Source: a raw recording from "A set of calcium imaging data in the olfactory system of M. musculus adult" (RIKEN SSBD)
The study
In vivo two-photon imaging of sensory neuron cell bodies, their axon terminals in glomeruli, and mitral/tufted cells, comparing activity during nasal airflow (natural breathing, artificial sniffing or continuous flow) and during odors at several dilutions.

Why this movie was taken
It is one of many recordings, not chosen for what it shows. A living, tracheotomized adult mouse expresses GCaMP3 (brighter when calcium rises) in mitral/tufted cells, inferred to be dendrites in glomeruli. Artificial sniffing is inferred, one cycle per 0.6 s. Octylamine 1:100 (inferred from the label) lasts 12 s; onset near 55 s, hence offset near 67 s, is inferred from signal timing, not recorded. Both panels show the same 262 x 24 µm strip, 0.66 µm per pixel. Top: fluorescence, lightly smoothed. Bottom: dF/F against the 48-53 s mean, 4 µm blur: black no change, red +30%, yellow +80%, white +150% or more, blue -25%, cyan -50%. 310 frames, 0.090 s apart, each the mean of 3 scans, cover 48.0-75.9 s of 81 s. There is no motion or bleaching correction; detector offset is not subtracted.

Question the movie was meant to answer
Does mitral/tufted fluorescence change around the odor period, where and when, and does it follow the sniff cycle?

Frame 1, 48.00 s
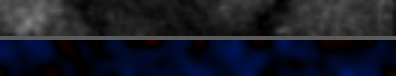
Mitral and tufted cells, the output neurons of the olfactory bulb, are at rest here before the odor. Each typically sends its apical dendrite into one glomerulus and branches there into a tuft, where axons of sensory neurons sharing one odorant receptor release glutamate. Periglomerular and short-axon cells shape that input by inhibition. Depolarization and spikes spreading through the tuft let calcium in, and GCaMP3 brightens, lagging and smoothing the electrical activity.

The strip probably crosses a few glomeruli: textured, labelled neuropil, brightest at one end, is interrupted by dim gaps that may be vessels or unlabelled juxtaglomerular cells. Resting brightness reflects expression and dendrite density as well as calcium, so the brightest patch need not be the most active.

In other work, airflow alone can drive sensory neurons, partly through mechanosensitivity, so artificial sniffing may impose a rhythm even without odor. Octylamine should then recruit only glomeruli whose receptors bind it, or whose cells are inhibited by neighbours.

At present, calcium is near baseline everywhere. Most of the strip lies slightly below its pre-odor mean, with small weak patches above it, which could be a low point between sniffs or noise; one frame cannot separate these.

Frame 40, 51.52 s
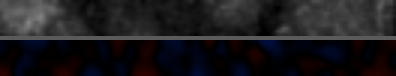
Mitral and tufted cells show no odor response in this interval, as expected 3 s or more before the inferred onset, but many already follow a weak rhythm. Dendritic calcium in the neuropil between the two ends rises and falls about every 0.6 s, with crests near 48.4, 48.9, 49.4, 50.2, 50.7 and 51.3 s. The swing is only 3-5% either side of the mean, and is clearest in a small textured patch that may be another glomerulus. The brightest glomerulus joins in less regularly, cresting at 9%, 18% and 8% in the first three cycles and only about 4% later. The far neuropil hardly takes part.

The period is the inferred sniff cycle, so each artificial inhalation probably excites sensory neurons that release a little glutamate here. In other mice, sensory and output neurons lock to sniffing without odor, partly through mechanosensation [PMC7378796]. The far neuropil's near silence argues against a field-wide brightness artefact, and the tissue shows almost no sideways movement at this rate, though sniff-linked depth changes were not recorded. The fluctuations leave a usable baseline for judging the odor response.

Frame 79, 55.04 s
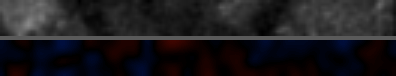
The mitral and tufted cells have not yet responded to odor at 55.04 s, about the inferred onset, but their weak sniff rhythm continues. The neuropil between the two ends, including its small textured patch, brightens by 3-8% near 51.9, 52.5, 53.15, 53.7, 54.3 and 54.9 s, one crest per 0.6 s cycle. The brightest neuropil, probably one glomerulus, follows with uneven strength: it dips about 8% at 52.15-52.24 s, then climbs from 6% below its mean at 53.51 s to 13% above by 53.78 s, falls back by 54.14 s, and crests again at 10% near 54.32 s. The far end stays within a few percent of its mean.

A change that fills this patch and largely stops at its border is more than pixel noise. Airflow-driven glutamate volleys onto sister cells, which share gap junctions and glutamate spillover, could produce it, with the volley varying from one inhalation to the next. Movement at each sniff would be expected to affect the far dendrites too, so it is a less likely explanation.

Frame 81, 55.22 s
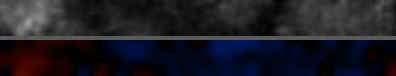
The tufts of the brightest glomerulus may be starting to respond to octylamine, but this is not yet distinguishable from their resting sniff rhythm. Their GCaMP3 signal dips to roughly 5-10% below the pre-odor mean at 55.13 s, then rises to 5-15% above it by 55.22 s, most clearly in the lower part of the patch. The rise is no larger than the crest at 53.78 s and comes at about the phase when an upswing is due, so size alone cannot yet mark it as recruitment.

If it is calcium, sensory axons probably released glutamate onto sister tufts together, at the inferred odor onset or with an inhalation. The speed is no objection, since purified GCaMP3 at 37 °C brightens with a half-time of roughly 0.04 s [PMC4630588], although noise may contribute.

Most other neuropil sits slightly below its mean. That is the expected low of the 0.6 s rhythm there, so it needs no inhibition from neighbouring glomeruli.

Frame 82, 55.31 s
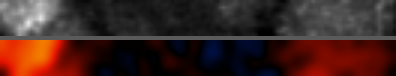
The mitral and tufted cells of the brightest glomerulus are now strongly recruited: within 0.09 s their tufts jump from about 5-15% to roughly 40-55% above the pre-odor mean, several times any earlier swing. Size alone now separates this from resting fluctuations, and the small rise at 55.22 s may have been its leading edge.

A steep rise filling the patch and weakening sharply at its border suggests that many sister tufts were depolarized nearly together. Probably an inhalation carried octylamine to sensory neurons whose converging axons released glutamate in a volley, which external tufted cells and gap junctions may amplify.

Neuropil toward the far end, probably another glomerulus, moves from slightly below its mean to about 15% above it, a weaker and still provisional response. The neuropil between stays near baseline, which argues against a uniform brightness change. Its faint deficits are too small to show inhibition.

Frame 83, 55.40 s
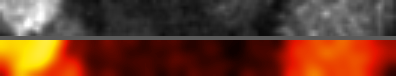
Octylamine now recruits a second population of mitral and tufted cells. Tufts toward the far end climb from about 15% to roughly 40-45% above the pre-odor mean, confirming the response called provisional at 55.31 s. This rise fills a patch and stops sharply at the dim gap beside it, so this is probably another glomerulus whose receptors bind the odor.

The brightest glomerulus keeps climbing, to about 80-90%, as calcium entry still outpaces clearance and GCaMP3 catches up. Dimmer neuropil along its border also rises, to about 35%, perhaps as part of the same glomerulus.

The far tufts now reach the level that the brightest ones held 0.09 s ago. Weaker or later sensory input, or slower local amplification, could explain this. The same lag of about 0.1 s recurs in three repeat trials, so it probably belongs to these glomeruli and is not a sampling accident.

Neuropil between them shifts only slightly above baseline, perhaps from scattered light, weak dendritic activity or the upswing of its own sniff rhythm. Its earlier faint deficits have gone, which gives no support for inhibition.

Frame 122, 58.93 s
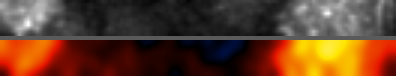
The mitral and tufted cells of both recruited glomeruli now follow the inferred sniff cycle on top of their odor response. Calcium peaks at about 125% above the pre-odor mean, at 56.04 s in the brightest glomerulus and 56.22 s in the far one, so the far tufts were late, not weak. The brightest glomerulus then swings by 20-40 points every 0.6 s, cresting near 56.7, 57.3, 57.8 and 58.5 s; the level of 35-40% at 58.29 s is a trough. The far tufts swing by 10-20 points and crest 0.15-0.2 s later. Each inhalation probably drives a glutamate volley, followed by partial calcium clearance.

Averaged over whole cycles, the brightest glomerulus falls from about 106% to 50%, and its border neuropil fades from about 53% to 14-19%. The far tufts fall from about 118% to 75-80%. Both decline while odor is probably still flowing, which fits receptor adaptation or presynaptic inhibition, with the brightest glomerulus adapting sooner.

Between them, the textured patch stays near baseline on average; its brief 1-4% dips are mostly troughs of its own rhythm, not clear lateral inhibition.

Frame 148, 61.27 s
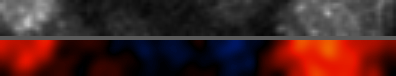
The mitral and tufted cells of both recruited glomeruli keep answering each inferred sniff while their responses decline. In the brightest glomerulus, calcium crests at 59.11, 59.74, 60.37 and 60.91 s, at about 71%, 52%, 58% and 48% above the pre-odor mean, with lows of 24-42% between, 0.6 s apart. This fits glutamate volleys separated by partial calcium clearance.

The far tufts swing too, by roughly 10-15 points, with crests at 59.38, 59.92, 60.55 and 61.18 s, about 0.2 s after the other glomerulus. Their cycle average falls from about 73% to 36%, more steeply than the brightest glomerulus, which goes from about 54% to 39%. Probably their sensory input desensitizes or presynaptic inhibition builds; in other mice, decline after a long odor was traced mainly to the sensory neurons [PMC4585128].

The delay means each glomerulus has its own timing within the sniff. In other work with artificial inhalation, mitral and tufted cells differ widely in latency and duration [PMC6597857].

The textured patch between them dips about 5-6% in its sniff troughs and averages only about 3% low by the end, leaving lateral inhibition unproven.

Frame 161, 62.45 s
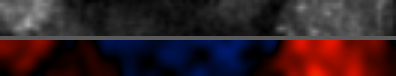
The mitral and tufted cells continue their sniff rhythm on falling responses. In the brightest glomerulus, GCaMP3 is low at 61.27, 61.8-61.9 and 62.45 s, with crests of roughly 30% at 61.45 s and 38% at 62.09 s above the pre-odor mean. The last low, near 10%, is the deepest of the three.

The far tufts crest at 61.72 s (38%) and 62.27 s (27%), with lows near 20% at 61.45 and 62.09 s. With a lag of about 0.25 s in a 0.6 s cycle, they look nearly opposite to the other glomerulus. This is best read as the same sniff-driven input arriving or acting later, because the lag has grown gradually from 0.15-0.2 s earlier in the odor. Movement is a weaker explanation: the far tufts hardly swung before odor, although the brightest glomerulus did. Reversals within 0.2 s are possible for GCaMP3, whose half-decay at 37 °C is about 0.13 s in purified protein [PMC4630588].

Neuropil between them now averages a few percent below its mean, still with small dips near the lows of the brightest glomerulus, the reverse of what inhibition from that glomerulus predicts. The waning response of the far tufts suggests continuing adaptation before the inferred odor offset.

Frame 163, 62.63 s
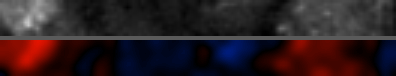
The brightest glomerulus's mitral/tufted tufts begin another upswing, the third in a row at the expected sniff phase. Their GCaMP3 signal climbs from about 10% to 20-25% above the pre-odor mean within 0.18 s of the low. This fits an inhalation driving a further glutamate volley, smaller so far than its predecessors, as adaptation would predict.

The far tufts again move oppositely, falling from roughly 20% to 9%, with their outer edge slipping just below the mean. They are in the waning part of a later wave, and the fall is about what GCaMP3's half-decay of roughly 0.13 s at 37 °C allows [PMC4630588]. Nearly all of the far glomerulus dims while nearly all of the brightest one gains. If the tissue had tilted or slipped through focus, some dendrites within a glomerulus should brighten as others fade, so calcium is the likelier cause of both changes.

One patch of neuropil between them stays about 7% below its mean throughout, with almost no swing in this half-cycle. Sustained suppression or slow focus drift could explain it.

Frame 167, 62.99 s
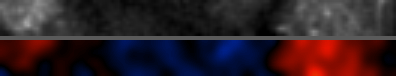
The brightest glomerulus's mitral/tufted tufts complete a third swing. Their GCaMP3 signal crests near 24% above the pre-odor mean at 62.72 s, then falls to roughly 9% by 62.99 s, 0.54 s after the last low. This crest is below the earlier 30-38% values, so a waning sensory drive remains plausible.

The far tufts again do the opposite, climbing from about 9% to 20%. Their 0.36 s climb is gentler than the preceding fall, as could happen if sensory input reaches these dendrites spread out in time and then stops abruptly, and it keeps their crest about 0.27 s behind the other glomerulus. Almost the whole far glomerulus brightens together while almost the whole of the brightest one dims. That coherence fits shared calcium entry within each glomerulus better than a focus shift, in which individual dendrites should appear and vanish separately.

Neuropil between them sits about 4-8% below its mean. Suppression is possible, but slow drift could do the same.

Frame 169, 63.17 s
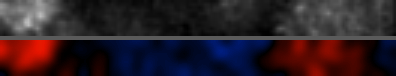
The mitral/tufted tufts of the brightest glomerulus begin a fourth upswing. Their GCaMP3 signal stays near 10% above the pre-odor mean until 63.08 s, then jumps to about 23% by 63.17 s. The low comes about 0.55-0.6 s after the one at 62.45 s, so the rhythm keeps the inferred sniff period, and a glutamate volley after inhalation probably drives it.

The far tufts fall from about 20% to 17%, then 11%, again out of step with the brightest glomerulus by nearly half a cycle. Within each glomerulus almost all of the neuropil moves the same way, so two waves of calcium, one delayed, remain likelier than movement. Both glomeruli return to nearly their 62.63 s levels, so the swings have stopped shrinking for now, perhaps because the adapted input has reached a plateau.

Neuropil between them stays about 5-8% below its mean through both phases, which fits tonic suppression or slow focus drift better than a sniff-locked effect.

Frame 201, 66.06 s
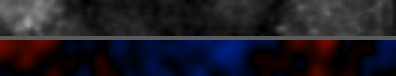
The mitral/tufted tufts of the brightest glomerulus keep answering every sniff, while the far glomerulus loses most of its remaining response, still before the inferred odor offset. In the brightest tufts, GCaMP3 crests at about 32%, 41%, 24%, 36% and 23% above the pre-odor mean, at 63.26, 63.9, 64.5, 65.07 and 65.7 s, with lows of about 10-20% between. The volleys therefore vary from sniff to sniff and do not simply wane.

The far tufts follow about 0.28 s later, with crests shrinking from 17% at 63.62 s to 6% at 65.97 s and lows near baseline from 64.5 s. Their cycle average falls from about 11% to 2%, which suggests continuing adaptation or presynaptic inhibition.

The textured patch between them averages about 8% below its mean, and its rhythm has shrunk to roughly a third of its pre-odor size, although the other glomeruli show that sniffing continues. Losing both level and rhythm suggests that odor suppresses the airflow-driven activity here, more than slow drift would. Lateral inhibition could do this, but so could weaker sensory glutamate, which accompanied nearly all mitral/tufted suppression in other work [PMC8059884].

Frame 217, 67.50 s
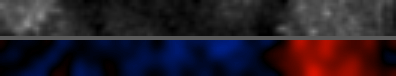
The mitral/tufted tufts of the brightest glomerulus lose their odor response just after the inferred octylamine offset, while the far glomerulus begins to gain signal. In the brightest tufts, two more sniff waves crest at about 16% above the pre-odor mean at 66.33 s and 22% at 66.96 s. GCaMP3 then drops to about 2% by 67.23 s and to baseline or just below by 67.50 s, when the next upswing would be due. That missing wave is what would be expected if odor-driven glutamate release has ended.

The far tufts hover between about -4% and 6%, still in their delayed rhythm, until 66.96 s, then climb without reversing to 17% by 67.50 s. This rise outlasts the usual half-cycle, so it is not another sniff swing. It could be an offset response, as inhibition lifts or sensory neurons recover from adaptation while odor thins. The whole far glomerulus brightens, and the same opposite turn appears near offset in three repeat trials, so an accidental focus shift is unlikely.

The textured patch between them stays about 8-11% low throughout, suggesting lasting suppression or slow drift.

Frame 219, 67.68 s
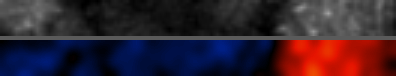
The mitral/tufted tufts of the far glomerulus keep gaining signal after the inferred octylamine offset, while those of the brightest glomerulus slip below rest. GCaMP3 in the far tufts climbs from roughly 17% to 30% above the pre-odor mean, with foci near 40%, the highest since about 62 s. The gain extends through the diffuse neuropil to the outer edge, which had been near baseline, and still stops sharply at the inner border.

So broad a rise is what shared calcium entry would produce: an offset response, as inhibition lifts or tufts rebound, or drive from lingering odor. In other mice, mitral cells occasionally respond at odor offset, whereas external tufted cells did not [PMC4219419]. The brightest glomerulus falls to about 7% below its mean, mostly as one unit, with its sniff upswing still missing. Post-odor suppression of its tonic, airflow-driven activity could explain this.

Neuropil between them stays about 5-10% low, so the far tufts' rise is local, not a field-wide brightening.

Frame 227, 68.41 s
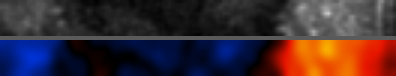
The far glomerulus's mitral/tufted tufts keep gaining signal about 1.4 s after the inferred octylamine offset, while the other recruited glomerulus sinks further below rest. GCaMP3 in the far tufts climbs from about 30% to 50% above the pre-odor mean, with a focus near 60%. The climb nearly pauses around 67.95-68.13 s and then resumes, reaching the outer edge. Because it outlasts a 0.6 s sniff without reversing, a single lingering-odor volley is unlikely. Repeated volleys, an offset response or gradual relief from inhibition remain possible.

The far bright spots keep their places and brighten with the neuropil around them, which favors calcium entry. In the opposite glomerulus the deficit deepens to about 15-20%, and its sniff rhythm, present before and during odor, is nearly gone. Losing level and rhythm together suggests that its airflow-driven activity is suppressed or that its sensory neurons are briefly less excitable. GCaMP3 reports falls below resting calcium poorly, so the true drop in activity could be larger than it looks, though a depth change could add to it.

Neuropil between them drifts closer to baseline in places, weakening the case for permanent drift there.

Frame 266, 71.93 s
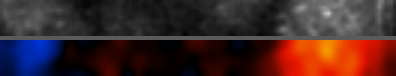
The far glomerulus's mitral/tufted tufts reach a late plateau and begin to decline, nearly 5 s after the inferred octylamine offset. Their GCaMP3 signal rises from about 50% to 65% above the pre-odor mean by 69.58 s, with a focus near 80%, and holds near 60% until about 70.9 s. It then eases to about 42% by 71.93 s, now with sniff-period dips at 71.20 and 71.84 s. GCaMP3 usually decays within about a second, so calcium must keep entering, from lingering odor or a prolonged offset discharge.

The other recruited glomerulus stays about 12-19% below rest, with almost no sniff swing. Its dimming follows its own resting texture, and a late far plateau of 65-75% with a similar near deficit recurs in three repeat trials. A stimulus-linked change is therefore far likelier than tissue that happened to settle at a new depth, although a small odor-linked movement is not ruled out.

Neuropil between them climbs from about 5-10% low to 4-8% above baseline by 71.1-71.3 s, and its sniff rhythm regains strength. Its earlier deficit was therefore reversible, as expected if suppression has lifted.

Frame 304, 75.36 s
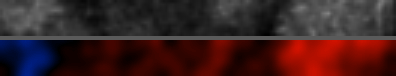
The far glomerulus's mitral/tufted tufts wind down their late, post-odor signal in sniff-sized steps. GCaMP3 there crests at 48%, 51%, 45%, 40%, 31% and 30% above the pre-odor mean, at 72.1, 72.65, 73.3, 73.8, 74.55 and 75.2 s, and each crest is followed by a drop of roughly 5-12 points. The outer margin falls from about 20% to 10% in parallel. Each inhalation therefore still drives these tufts, which swung hardly at all before odor. Lingering octylamine, or a sensory population left more responsive to airflow, could explain this; activity tapers and does not stop abruptly.

The other recruited glomerulus remains about 7-17% below rest, with only a weak rhythm, so its suppression is slow to lift. A single change of tissue depth cannot easily explain a sniff-locked decline confined to the far tufts.

Neuropil between them averages roughly 3-8% above baseline and again swings with the sniff, reaching about 14% in the textured patch at 74.09 s. Its rhythm is back to about its pre-odor size, while the far tufts crest about 0.35 s after it.

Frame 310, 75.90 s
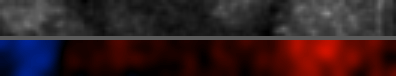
The far glomerulus's mitral/tufted tufts end the movie still elevated and still following the sniff. Their GCaMP3 signal dips to about 18% above the pre-odor mean at 75.45 s, climbs to about 28% by 75.72 s, with its brightest focus near 35%, then falls to about 17% by 75.90 s. This swing continues the series of crests seen about every 0.6 s since 71.5 s, so repeated volleys of sensory glutamate, from lingering odor or airflow itself, probably sustain the residual signal.

Nearly the whole far glomerulus rises and falls together, as shared calcium entry would produce. The fall over 0.18 s is also compatible with GCaMP3, whose half-decay is about 0.13 s at 37 °C in purified protein [PMC4630588].

The other recruited glomerulus stays about 10-12% below rest without a clear swing, so its airflow response has not recovered 9 s after the inferred offset.

Neuropil between them slips from about 8% to near baseline and partly recovers, the usual course of its own sniff rhythm.

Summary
Mitral and tufted cells receive glutamate from sensory axons in glomeruli, and GCaMP3 reports the resulting dendritic calcium. Before odor, the brightest glomerulus and the neuropil between the two ends already swing by a few percent every 0.6 s, the inferred sniff period, while the far glomerulus hardly does. At 55.31 s the brightest glomerulus jumps to about 40-55% above rest, and the far one reaches about 43% at 55.40 s. Both peak near 125%, at 56.04 and 56.22 s, while neuropil between them stays near baseline, consistent with octylamine activating only some receptor types. Both then follow each sniff as their responses decline, probably through receptor adaptation or presynaptic inhibition. The far tufts crest 0.15-0.2 s after the others early in the odor and nearly 0.3 s after them late, so the two come to look opposed. After offset they part: the far tufts rise to about 65% by 69.58 s and are still about 17% up at 75.90 s, while the brightest glomerulus falls 15-20% below rest and nearly loses its rhythm. Neuropil between them sinks about 5-10% during late odor, with a weaker rhythm, then recovers.

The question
Answered for this recording. Mitral/tufted fluorescence rises in two separate patches, probably glomeruli, at 55.31-55.40 s, peaks near 56.0-56.2 s and wanes during the odor. It follows a 0.6 s rhythm before, during and, in the far glomerulus, after odor, although sniffs themselves were not recorded. Movement is unlikely to be the main cause: the far dendrites hardly swing before odor, each glomerulus brightens or dims as a whole, no sideways shift larger than about 0.1 µm occurs at the sniff rate, and three repeat trials show the same lags. A slow sideways drift of about 1 µm does occur, and depth changes were not measured. Because odor onset was inferred from this signal, response latency cannot be measured. The changes after 67 s also recur in the repeats, so they are tied to the stimulus and probably reflect calcium, at least in the far glomerulus.

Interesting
1. The far glomerulus starts about 0.1 s after the other, and its sniff waves lag by 0.15-0.2 s early in the odor, nearly 0.3 s late and about 0.35 s after offset. Its receptors, sensory input or local circuit may act later within a sniff, and increasingly so as it adapts. Confidence in the lag is high, since it recurs in four trials, and low for the cause. Recorded valve and sniff times, sensory axon imaging and several dilutions would test it.

2. The far tufts brighten for seconds after inferred offset and become sniff-locked, while the other glomerulus falls below rest. Lingering odor, recovery from adaptation, an offset discharge or relief from inhibition could lift the far tufts. Confidence that calcium contributes is fairly high for the far rise and moderate for the deficit, which coincides with loss of rhythm. A calcium-insensitive red label, odor-concentration recording and blank trials would separate these.

3. Airflow alone drives some neuropil rhythmically, and odor reduces both the level and the rhythm there. This could be lateral inhibition or weaker sensory glutamate; other work found that mitral/tufted suppression usually came with suppressed glutamate [PMC8059884]. Confidence in suppression is moderate. Glutamate imaging in the same patch, and pausing or changing the sniff rate, would distinguish them.

